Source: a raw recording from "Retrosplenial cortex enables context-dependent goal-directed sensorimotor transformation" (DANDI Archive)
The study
Thirsty head-fixed mice lick for water after a brief whisker deflection, rewarded in only one of two background noises; licking after a tone is always rewarded. The authors ask how context changes cortical activity flow from sensation to movement.

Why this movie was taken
One of many sessions combining widefield imaging with a blue laser spot aimed at one site per trial, to excite inhibitory neurons (VGAT-ChR2, inferred). Awake mouse PB189, left dorsal cortex through the skull; jRGECO1a, brighter = more population calcium (no single cells). One dF/F panel, -3.3% black to +10.8% white; anterior right, lateral up, midline along bottom; top right corner outside brain. Pixels 27.8 µm, enlarged 2x; 0.1 s per frame (5 averaged). Four 5 s trials in brown noise (whisker unrewarded) are joined, so the picture jumps at 5, 10, 15 s. Laser: 1-2 s (no stimulus, no lick) at x 27%, y 17%; 6-7 s (tone at 6 s, lick ~6.4 s, water) and 11-12 s (no stimulus, no lick) at the control site off the left edge; 16-17 s (whisker at 16 s, lick ~16.7 s, no water) at x 94%, y 46%. A bright laser spot is artefact. Blood volume and motion uncorrected; other movements unlisted.

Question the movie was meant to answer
Does cortical brightness change around stimuli, licks and laser, where and when?

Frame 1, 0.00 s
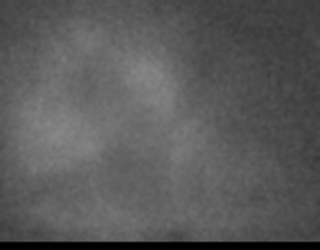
The left dorsal cortex of this thirsty mouse contains visual areas posteriorly, auditory cortex posterolaterally, somatosensory maps of whiskers, face and limbs laterally and centrally, retrosplenial cortex near the posterior midline, and motor areas anteriorly. Excitatory neurons within and between these areas, together with thalamic input, carry activity from sensation toward movement, while local GABAergic interneurons limit its spread. When neurons fire, calcium enters and jRGECO1a brightens, so each point sums many cell bodies, dendrites and axons, with uncorrected blood volume mixed in.

The experiment asks how context gates this flow: in brown noise a whisker deflection earns nothing, whereas the tone still earns water. Blue light should drive ChR2-bearing inhibitory neurons, whose GABA would silence nearby pyramidal cells. The first site, lit from 1 s, lies over auditory cortex, just posterolateral to the whisker somatosensory areas.

Before any laser or stimulus, the cortex is awake and unevenly active. Signal is modestly raised, by roughly 3-4%, in posterior cortex (probably visual) and in a lateral band beside whisker cortex that is probably face somatosensory, while frontal motor cortex sits lower, near 1-2%. This could be spontaneous activity or activity tied to unrecorded body or whisker movement; slow blood-volume differences could also contribute, and one frame cannot separate them.

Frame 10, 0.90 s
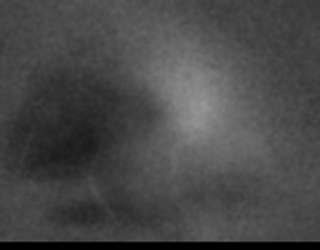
The cortex is redistributing its own activity before any laser or stimulus, probably through spontaneous population events or an unrecorded movement. A compact lateral population, probably face somatosensory cortex between the whisker and mouth maps, surges to roughly 5% at 0.2 s and largely collapses by 0.3 s, while posterior cortex stays moderately active. By 0.6 s a more anterior population, at the expected place of tongue/jaw somatosensory cortex, brightens as a medial patch behind it falls just below baseline. That anterior activity weakens at 0.8 s and returns near 4.5% at 0.9 s, when posterior cortex drops to about -1.5%.

The regions therefore change in different directions, which argues against a uniform illumination change. A likely cause is shifting recurrent and thalamic excitation, with pyramidal firing falling posteriorly and residual calcium being cleared. Such fast reversals are hard to explain by blood volume alone, although visible vessel-like lines show that blood or motion contributes. Laser-driven inhibition cannot explain the posterior drop, since the laser is not yet on.

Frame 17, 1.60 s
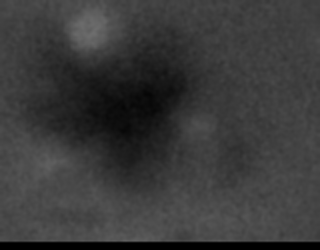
Visual and whisker somatosensory cortex lose activity while the laser lights auditory cortex, and the earlier orofacial event ends. The population on tongue/jaw somatosensory cortex falls from about 4.5% at 0.9 s to near 1% by 1.2 s, with only a small weak focus just behind it at 1.6 s. The laser spot itself is artefact and hides the calcium beneath it.

Medial to the spot, the signal drops to about -2.5% at 1.1 s, partly rebounds at 1.2 s, then falls to nearly -3% in visual cortex by 1.4 s. By 1.6 s visual cortex is recovering and the trough has moved anteriorly onto whisker and neighbouring face somatosensory cortex, where it reaches about -2.7%. Probable retrosplenial cortex stays above baseline.

ChR2-driven interneurons could cause this by silencing auditory pyramidal cells and withdrawing the excitation they send to neighbours; in other mouse cortex such silencing reaches a millimetre beyond the lit interneurons (PMC6892606), about the distance to whisker cortex. However, the posterior drop began before the laser, and the trough wavers and moves under a fixed spot, so ongoing spontaneous dynamics probably contribute. Control-site trials are needed to separate these.

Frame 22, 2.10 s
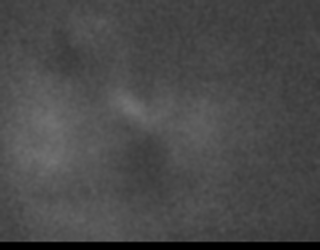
Whisker somatosensory cortex and its neighbours regain activity abruptly as the laser goes off, which fits release from ChR2-driven inhibition. While the light is on, a trough of about -2 to -2.5% persists over whisker and face somatosensory cortex, medial and anterior to the lit auditory site, wavering in shape and still about -2% at 1.9 s. It shrinks at 2.0 s to about -1.5% and is almost gone at 2.1 s, just as the spot artefact disappears. An oblique strip inside the former trough, beside whisker cortex, now reaches roughly 2.5%, probably somatosensory pyramidal cells firing again as GABA is withdrawn, perhaps with the rebound known from other photoinhibition experiments (PMC6892606). So fast a rise suggests fresh calcium entry more than blood volume.

Recovery is uneven: a weak depression lingers beside the former spot and in a more medial patch. Visual cortex was already brightening from 1.7 s, with the light still on, so spontaneous activity also contributes. The offset timing strengthens the case for laser-driven suppression, but one trial cannot exclude coincidence with a spontaneous upswing or unrecorded movement.

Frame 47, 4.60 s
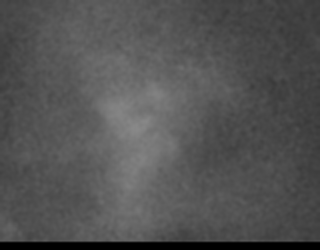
Somatosensory cortex overshoots just after the laser ends, then cortex keeps generating large, shifting activity without laser, stimulus or lick. The former trough becomes a bright V beside whisker and face cortex, near 6% at 2.3-2.4 s, with whisker cortex itself at about 4.5%. Such an overshoot fits rebound excitation, which in other mouse cortex fades over hundreds of milliseconds after photoinhibition ends (PMC6892606). At 2.5 s visual cortex and the lateral population are still near 4-5%, while cortex just anterior is low. By 2.9 s posterior activity has collapsed, and a probable retrosplenial patch falls to about -1.3%.

Broad anterolateral and posterior activity returns at 3.4 s and weakens by 3.8 s. The population on tongue/jaw somatosensory cortex then surges to about 6% at 4.2-4.3 s. It is down to about 2% by 4.6 s, when a band of roughly 4% spans central cortex from lateral to medial. Such rapid local reversals suggest changing neuronal calcium more than blood volume.

The late tongue/jaw surge is as large as the overshoot, so size alone cannot prove rebound. The trough's location and its 0.9 s duration, matched to the light, make a laser effect plausible but unproven.

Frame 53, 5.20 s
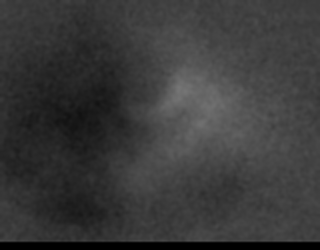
A lateral population, probably face somatosensory cortex, gathers its activity into one focus as the first trial ends, with no laser, stimulus or lick. The broad 4.6 s band contracts to a compact source at about 5% by 4.9 s, consistent with strong local recurrent or thalamic drive while neighbouring populations quieten.

The change at 5.0 s is the join to the tone trial, so that focus's fate is unknown. Here a posterior patch and a central oblique band start weakly active. By 5.1 s orofacial somatosensory cortex brightens; at 5.2 s activity there is broader, at about 2.5-3%, while posterior cortex falls abruptly to about -2%, along with a posteromedial, probably retrosplenial, patch. Tone and laser are still 0.8 s away, so neither caused this.

The anterior-up, posterior-down pattern resembles 0.9 s, suggesting a recurring spontaneous or movement-related state. A drop within 0.1 s is fast, but jRGECO1a signals in some transgenic mice halve in 0.11-0.18 s (PMC6181368), so synchronous loss of firing could produce much of it; motion or blood may add.

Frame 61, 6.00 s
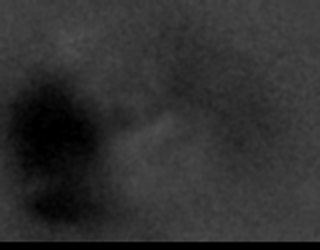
Visual cortex enters a deep low-activity state just before the tone and control-site laser, while the anterior activity fades. The orofacial somatosensory population peaks at about 3% at 5.3 s. By 5.5 s its activity has become an oblique anterolateral band along the orofacial sensorimotor maps, with a trough opening behind it in probable face and limb somatosensory cortex. That band persists at 5.7 s but is gone by 5.9 s, when a weak, more medial central population is active instead. The sequence fits excitation passing between connected populations, though separate activations would look similar.

Posterior cortex, probably visual, sits near -2 to -3%, climbs almost to baseline at 5.6 s, then drops again to the display floor by 5.9 s. Probable retrosplenial cortex is also low at 6.0 s. Withdrawn excitation could produce this; the 0.1 s reversals are larger than blood and motion produce in a calcium-insensitive mouse under similar imaging, so they are probably mostly neuronal.

This frame spans the first 0.1 s of the tone, and auditory cortex brightens by about 1%, to 0.6%. That may be the first tone response, but a faint patch was already there at 5.9 s. Posterior recovery alone will not prove a sensory response.

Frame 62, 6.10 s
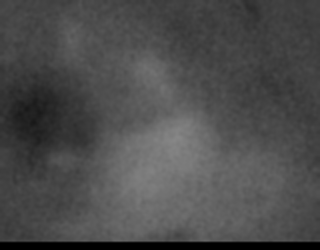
Cortex activates widely within about 0.1 s of the tone and control-site laser, before the lick at about 6.4 s. The central population, probably forelimb, and its hindlimb/trunk neighbour rise from near baseline to about 3.5-4%. Medial frontal and anterolateral motor cortex both climb from just below baseline to roughly 2%, tongue/jaw motor cortex to about 1%, and a lateral patch near secondary somatosensory cortex also brightens.

The tone could recruit these areas through arousal, movement preparation or a quick body movement. The posterolateral patch lies over auditory cortex and climbs further, to about 1.5%, which fits sound input, although other areas rise more. The uneven rise argues against laser light leaking evenly across the field, though the mouse may have seen the flash.

Probable retrosplenial cortex climbs from about -3% to near or slightly above baseline, and visual cortex partly recovers, leaving a trough near -1.5%. Averaged over the cortex the signal rises about 2% in this one step, more than twice any earlier 0.1 s rise here, so the timing and breadth favour an evoked response over a spontaneous surge.

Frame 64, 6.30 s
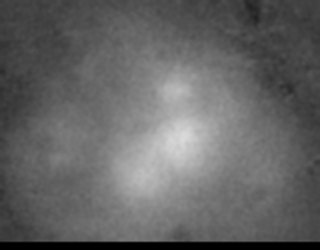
The mouse's sensorimotor cortex is now strongly active before the detected lick at about 6.4 s. Central cortex, probably forelimb somatosensory, climbs from about 3.5% to 7% at 6.2 s and 8-9% at 6.3 s. A posteromedial neighbour, probably hindlimb or trunk, rises with it, and a separate lateral focus, possibly mouth or face cortex, becomes distinct at 6.3 s at about 7%.

The separate foci suggest excitation of several body maps, perhaps through thalamic feedback from a postural or early orofacial movement, with recurrent and motor input adding to it. Licking may begin before contact is detected, so this need not be purely preparatory.

Posterior cortex lags, still partly depressed at 6.2 s but near 3% at 6.3 s, suggesting wider arousal or movement-related recruitment. The growing, sustained response strengthens the case for a tone-triggered event, although a seen laser flash remains possible. Sharp dark streaks near the anterolateral edge suggest brain motion, which cannot easily explain the smooth foci.

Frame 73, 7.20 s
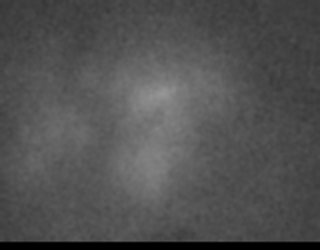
Central somatosensory cortex is driven hardest after licking starts, then the whole network subsides. The probable forelimb and trunk populations, separate at 6.3 s, merge into one oblique active zone by 6.6 s and peak near 11% at 6.7 s, about 0.3 s after the detected lick. Lateral orofacial somatosensory cortex broadens to about 6-7% at 6.6 s. The zone had already reached about 8% before the lick, so tongue, water and body-movement feedback through thalamus probably adds to a response already under way. Frontal motor cortex is recruited more weakly, at 3-5%, and a posterior focus, probably visual cortex, flares to about 5% at 6.4 s.

The fall begins by 6.9 s, before the laser ends, so laser offset did not start it. The central zone drops to about 7%, then 3-4% by 7.2 s, when a lateral face somatosensory focus persists at 4-5%. Firing is probably waning, with calcium clearance setting the pace; incoming blood absorbing light may steepen the fall.

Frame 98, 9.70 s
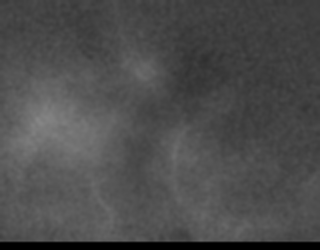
Activity passes from the sensorimotor network back to posterior cortex after the rewarded lick. The medial central population loses its share by 7.6 s, and at 7.9 s medial visual and probable retrosplenial patches dip together, the visual one to about -1.6%. A lateral face somatosensory focus holds near 3-4%, consistent with continued mouth or body feedback, though later licks are not marked. It surges again to about 5.5% at 8.5 s, then the population on tongue/jaw somatosensory cortex joins, reaching nearly 5% at 8.9 s. That activity wanes by 9.4 s and is near baseline by 9.7 s, as visual cortex climbs to about 4%. This resembles the front-back shifts seen before the tone, so it may be the network resuming that state or a late reward-related change.

Vessel-like curved lines emerge from about 8.1 s and persist. About 1.5 s after peak activity, this fits delayed blood flow, perhaps more oxygenated blood in draining veins absorbing less red light, so blood now colours the slower signals.

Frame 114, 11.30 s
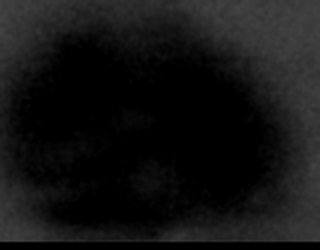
Almost the whole dorsal cortex falls into a deep low-activity state during the control-site laser, without stimulus or lick. After the 10.0 s join to this new trial, face and tongue/jaw somatosensory cortex surge to about 4% at 10.2 s. By 10.5 s tongue/jaw cortex is active alongside visual cortex; a face focus of about 4% at 10.6 s follows, and all return near baseline by 10.8 s. At 11.0 s an oblique band over tongue/jaw sensorimotor cortex dips to about -2.4%, with weaker posterior dips near -1%; by 11.3 s most areas are at or below the display floor, so the true depth is unknown.

This is probably a synchronous pause in excitation after the surge, as known from quiet wakefulness, with calcium clearing from many neurons. Blood or motion may add to it. Signal at the margins, mostly beyond active cortex, does not move, which argues against dimmed illumination.

The control light may not be inert: visual cortex, nearest that site, also falls in four other stimulus-free control-site trials of this mouse and another, so stray light exciting interneurons is plausible, though a seen flash could act similarly. A rise under the same light after the tone shows that strong drive overrides it. So large a fall also weakens any simple attribution of the first trial's trough to local inhibition.

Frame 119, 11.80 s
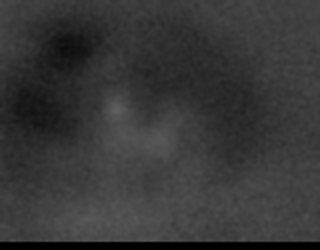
Cortex is climbing out of its widespread low-activity state, with central populations restarting first while the control-site laser is still on. A focus beside whisker somatosensory cortex rises from near the display floor to about baseline at 11.4 s. It weakens by 11.5 s as a medial neighbour and posterior cortex sink back to the floor. A new focus appears just lateral to whisker cortex at 11.6 s, still below baseline, and by 11.8 s two linked foci, on whisker cortex and more medially, reach about 1.5%, with medial cortex near or slightly above baseline.

Recurrent and thalamic excitation probably reignites these populations locally before spreading, like the down-to-up transitions known from quiet wakefulness. The shifting foci are hard to explain by uniform light changes; motion or blood may add to the 0.1 s swings.

Two posterior patches, over auditory and lateral visual cortex, remain lowest, near -2%. The auditory patch lies close to the first trial's laser site, which is now unlit, so direct illumination there is not needed to depress it. Both face the control site, so stray light could be holding them down, whereas central recovery before laser offset argues against steady inhibition of the whole cortex.

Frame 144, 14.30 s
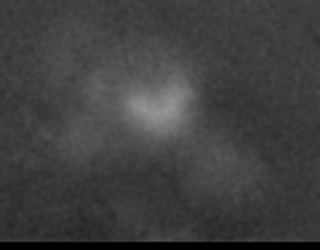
Cortex cycles between low and active states after the control laser ends, with no stimulus or detected lick. Visual cortex climbs back first, with a posteromedial focus and an anterolateral band weakly active at 12.2 s, but by 12.6 s central and anterior populations are back at about -2 to -3%. This trough, 0.6 s after light-off, shows that such depth does not require ongoing illumination, though an after-effect is possible.

Posterior and whisker cortex then restart, reaching about 2.5% at 13.0 s, while tongue/jaw sensorimotor cortex sinks to the display floor at 13.1-13.3 s, so front and back move in opposite directions. Visual cortex holds about 3.5% at 13.5 s. As it contracts at 13.9 s, a hindlimb or trunk population activates. By 14.2 s a lateral focus, probably face somatosensory cortex beside the whisker map, rises to nearly 6%, easing to 4.5% as it curves forward at 14.3 s, with weaker activity anteromedially, probably in motor cortex. Known somatosensory-motor connections could link these, and recurrent or thalamic excitation, or an unrecorded movement, could start them. Similar lateral foci at 0.2 and 4.9 s suggest a recurring event.

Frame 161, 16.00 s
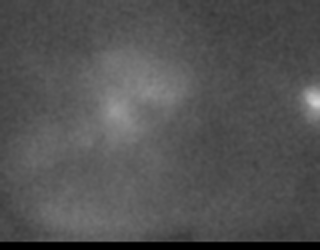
Cortex carries its own activity to the end of one trial and again before the next stimulus, so the whisker deflection arrives in an already active network. The lateral face focus moves anteriorly at 14.6 s, flares to about 6% at 14.8 s, and by 14.9 s has given way to weaker activity, about 3.5%, in tongue/jaw sensorimotor cortex, as a probable retrosplenial dip to roughly -2% fades. This suggests excitation passing between somatosensory and motor maps, though separate activations would look similar.

After the 15.0 s join, a different state appears. At 15.2 s, tongue/jaw sensorimotor cortex is low while posterior cortex is mildly active. It recovers by 15.4 s, and a weak band over whisker and face cortex forms by 15.7 s.

In the frame spanning the first 0.1 s of the deflection, whisker primary somatosensory cortex rises by about 1.5% to 4.6%, and whisker secondary somatosensory cortex by a similar amount, the two largest gains in cortex. This fits thalamic whisker input, which in similar mice first excites these two areas (PMC8285666), although the whisker focus was already active. The laser now lights the far anterior edge of frontal cortex, nearly 2 mm ahead of tongue/jaw motor and anterolateral motor cortex; no surrounding suppression is visible.

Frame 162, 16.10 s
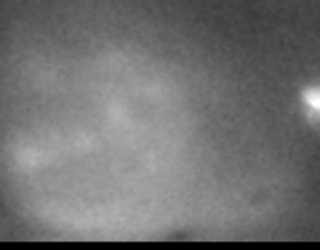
The whisker response is joined within about 0.1 s by posterior, central and medial cortex, well before the lick at about 16.7 s. Whisker primary somatosensory cortex climbs to about 6% and whisker secondary somatosensory cortex to about 4.5%, both up roughly 3% since before the deflection. Hindlimb or trunk and probable retrosplenial populations climb from roughly 2-3% to 5.5-6%, and a posterior focus, probably visual cortex, reaches about 6%.

Whisker input through thalamus may have triggered this, but the even larger posterior and medial gains suggest arousal, a startle-like movement or a seen laser flash as well. The flash alone seems insufficient, because laser onset without a stimulus was followed by a net fall in this mouse.

Frontal cortex is recruited less strongly: medial frontal cortex rises to nearly 4%, anterolateral motor cortex to about 2.5% and tongue/jaw motor cortex to just over 2%. Laser-driven inhibition could restrain the anterior areas, but they were also the weaker ones just after the tone under the control laser. The rise far from the spot argues against simple light leak; motion may add to it.

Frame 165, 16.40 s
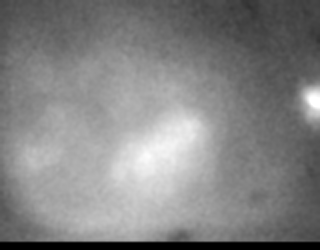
The mouse's central sensorimotor cortex surges well before the lick detected at about 16.7 s, as the broad activation becomes concentrated there. Populations on probable forelimb and hindlimb or trunk maps climb from about 5% to 8.5% by 16.2 s, then form a sharper oblique zone near 10% at 16.4 s. Whisker cortex levels off near 6%, so the early whisker response no longer leads, and the probable visual focus peaks near 8% at 16.2 s and then eases.

Thalamic feedback from a startle or postural movement, amplified by recurrent excitation, could drive this. In similar mice a whisker stimulus excites whisker cortex first and limb/trunk and motor areas later, with much of the later activity tracking movement (PMC8285666). A similar oblique zone followed the tone and was also strong before that lick, which suggests a shared arousal or movement response more than water feedback.

Medial frontal cortex reaches about 4.5%, and tongue/jaw motor and anterolateral motor cortex about 3.5%. Frontal laser inhibition, if effective at that distance, does not prevent these areas from joining or the central surge.

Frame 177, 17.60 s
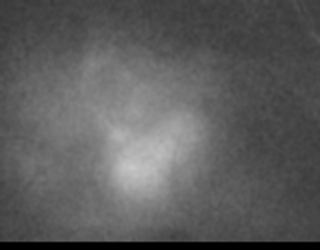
The mouse's probable mouth-face cortex joins the central surge just before the unrewarded lick at about 16.7 s. A compact lateral focus, absent at 16.4 s, reaches the display maximum of nearly 11% at 16.6 s as the central zone exceeds it. Tongue/jaw motor and anterolateral motor cortex peak with it, at about 6%. The focus eases to about 9% at 16.8 s and 6-7% at 17.0 s. A lateral focus also emerged 0.1 s before the tone-trial lick, so tongue or jaw movement, with feedback through thalamus, probably drives it. Its quick loss fits an unrewarded lick without sustained drinking.

As the light ends, a second wave follows: the central zone rekindles to over 10% at 17.1 s, orofacial and frontal areas regain about 1%, and probable visual cortex returns to nearly 8%. An unmarked movement or release from inhibition could cause it. Broad activity falls sharply by 17.4 s, but probable forelimb and trunk cortex still holds about 6-7% at 17.6 s, so water is not needed to sustain it; posture or whisking may do so.

Frontal motor cortex is back near 1-2% by 17.6 s. The frontal light prevented neither the tongue/jaw motor rise nor this lick.

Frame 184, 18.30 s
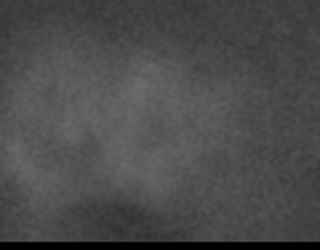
The unrewarded response now winds down: probable forelimb and trunk cortex loses its sustained drive about 1.1-1.6 s after the lick. These populations hold near 7% through 17.8 s, while neighbouring lateral somatosensory cortex rises modestly to about 5%, so this is not yet a simple decay. The medial core then falls to about 4-5% at 18.0 s and 2% by 18.3 s. It fades faster than the lateral part, leaving both similarly weak.

Firing probably drops as posture or whisking settles and thalamic and recurrent excitation subside, with calcium clearance setting much of the decline. Laser light ended at 17 s, so its offset cannot directly explain this timing. Blood arriving after the surge could absorb light and steepen the fall.

A probable retrosplenial patch dips to about 0% at 18.3 s, while a posterior strip, probably visual cortex, holds near 2%. This suggests regional activity is diverging again, but the dip is only one frame old.

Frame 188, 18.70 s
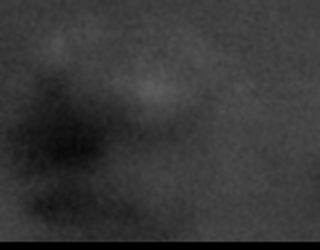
Posterior and midline networks drop out of the post-lick active state into a low-activity state, while frontal cortex barely changes. The probable retrosplenial dip was real: it persists at 18.4 s and deepens to about -2.5% at 18.5 s. It then shrinks at 18.6 s and spreads posteriorly again at 18.7 s. Probable visual or association cortex follows, falling from about 2% to a small trough near -1% at 18.6 s and a broad one near -2.7% at 18.7 s.

Pyramidal firing there is probably pausing together as recurrent and thalamic excitation is withdrawn. Blood arriving after the surge could add to the loss, but the trough is posterior to the most active zone and flickers too quickly for blood alone; motion may contribute.

Central cortex sinks to around baseline by 18.6 s, then a lateral, probably somatosensory, focus restarts at about 2% at 18.7 s. This resembles the earlier anterior-posterior alternation, so spontaneous dynamics are probably resuming 1.7 s after light-off.

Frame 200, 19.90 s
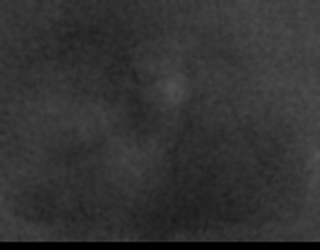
Posterior cortex passes through one more deep low-activity state and recovers, as the network settles into weak, local activity about 3 s after the unrewarded lick. The probable visual trough thins to an oblique band at 18.9 s, deepens to about -3% at 19.1-19.3 s with whisker cortex at about -2%, contracts to a compact patch at 19.5 s and is nearly filled by 19.7 s. Probable retrosplenial cortex recovers earlier, from 18.9 s, so the two areas are not locked together.

An anterolateral orofacial sensorimotor band is weakly active at 19.3 s, a lateral focus beside whisker cortex reaches about 2.5% at 19.5 s, and a more medial population, probably hindlimb or trunk, follows at 19.7 s, as tongue/jaw cortex in the former band falls to about -1.5%. Excitation may be passing backward, leaving a local pause, although separate events would look similar.

By 19.9 s only a small lateral focus near 1% remains, while medial cortex in front of the retrosplenial area dips to about -1.5%. With no laser or stimulus, this is probably spontaneous alternation, with blood or motion adding to it.

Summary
Excitatory neurons in sensory, association and motor cortex excite one another through cortical and thalamic loops, while GABAergic interneurons limit the spread; jRGECO1a reports their summed calcium, mixed here with blood and motion. This cortex was never at rest. Without stimuli, activity shifted among face, tongue/jaw, limb and visual populations (0-0.9, 2.5-5.2, 12.2-14.9 s), and nearly all areas fell together at 11.3 s.

After the tone (6.0 s), auditory cortex brightened faintly and central and medial cortex strongly by 6.1 s, before the 6.4 s lick; central, probably limb and trunk, cortex peaked near 11% at 6.7 s. After the whisker deflection (16.0 s), whisker primary and secondary somatosensory cortex made the largest gains in the first 0.1 s, and posterior, central and medial cortex joined by 16.1 s. Central cortex neared 10% at 16.4 s; a probable mouth-face focus and tongue/jaw motor cortex peaked at 16.6 s, just before the unrewarded lick. A second wave came at 17.1 s. Activity then faded by 18.3 s, and posterior cortex entered deep troughs (18.7-19.3 s). Both stimuli thus preceded broad sensorimotor activation, probably combining sensory input, arousal and movement.

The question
Yes for stimuli and licks, with limits. Averaged over cortex, brightness rose by 3-4% after tone and whisker, against at most about 1% at stimulus-free times, strongest centrally before and around licks (6.3-6.8, 16.4-16.8 s). Laser onset without a stimulus was followed by falls, so the flash alone does not explain the rises, but sensory input, arousal and movement cannot be separated. The whisker-area response began from existing activity and rests on one trial.

Laser effects remain unproven. Lighting auditory cortex accompanied a trough over visual and whisker cortex and an overshoot near 6% after light-off (1.1-2.4 s), consistent with inhibition and rebound, but the posterior fall began before the light. The control site may not be inert: visual cortex fell there in this movie (11.3 s) and in four other stimulus-free trials in two mice. Far-anterior frontal light did not prevent frontal activation or the lick. Four trials, all in one noise context, cannot test context gating.

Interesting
1. Anterior and posterior cortex sometimes moved in opposite directions (0.9, 5.2, 13.1 s), but they also rose together at 2.5 s, and across stimulus-free frames visual and tongue/jaw cortex were nearly uncorrelated. Some moments could reflect switching between movement-related and resting states. Confidence is low; face and body video, pupil tracking and blood-corrected imaging could test it.

2. Tone and whisker trials converged on a similar central zone (6.6, 16.4 s), strong even without water. It may carry posture or arousal signals rather than stimulus identity. Confidence is moderate, from one trial each; compare many hit and miss trials, aligned to first movement, without laser and in both contexts.

3. A lateral focus became distinct about 0.1 s before both detected licks (6.3, 16.6 s), perhaps reporting jaw or tongue movement before spout contact, or preparation. Confidence is low to moderate, since nearby foci occurred without detected licks (0.2, 4.9, 10.2, 14.8 s). High-speed mouth video, map localisation and local silencing could test this.

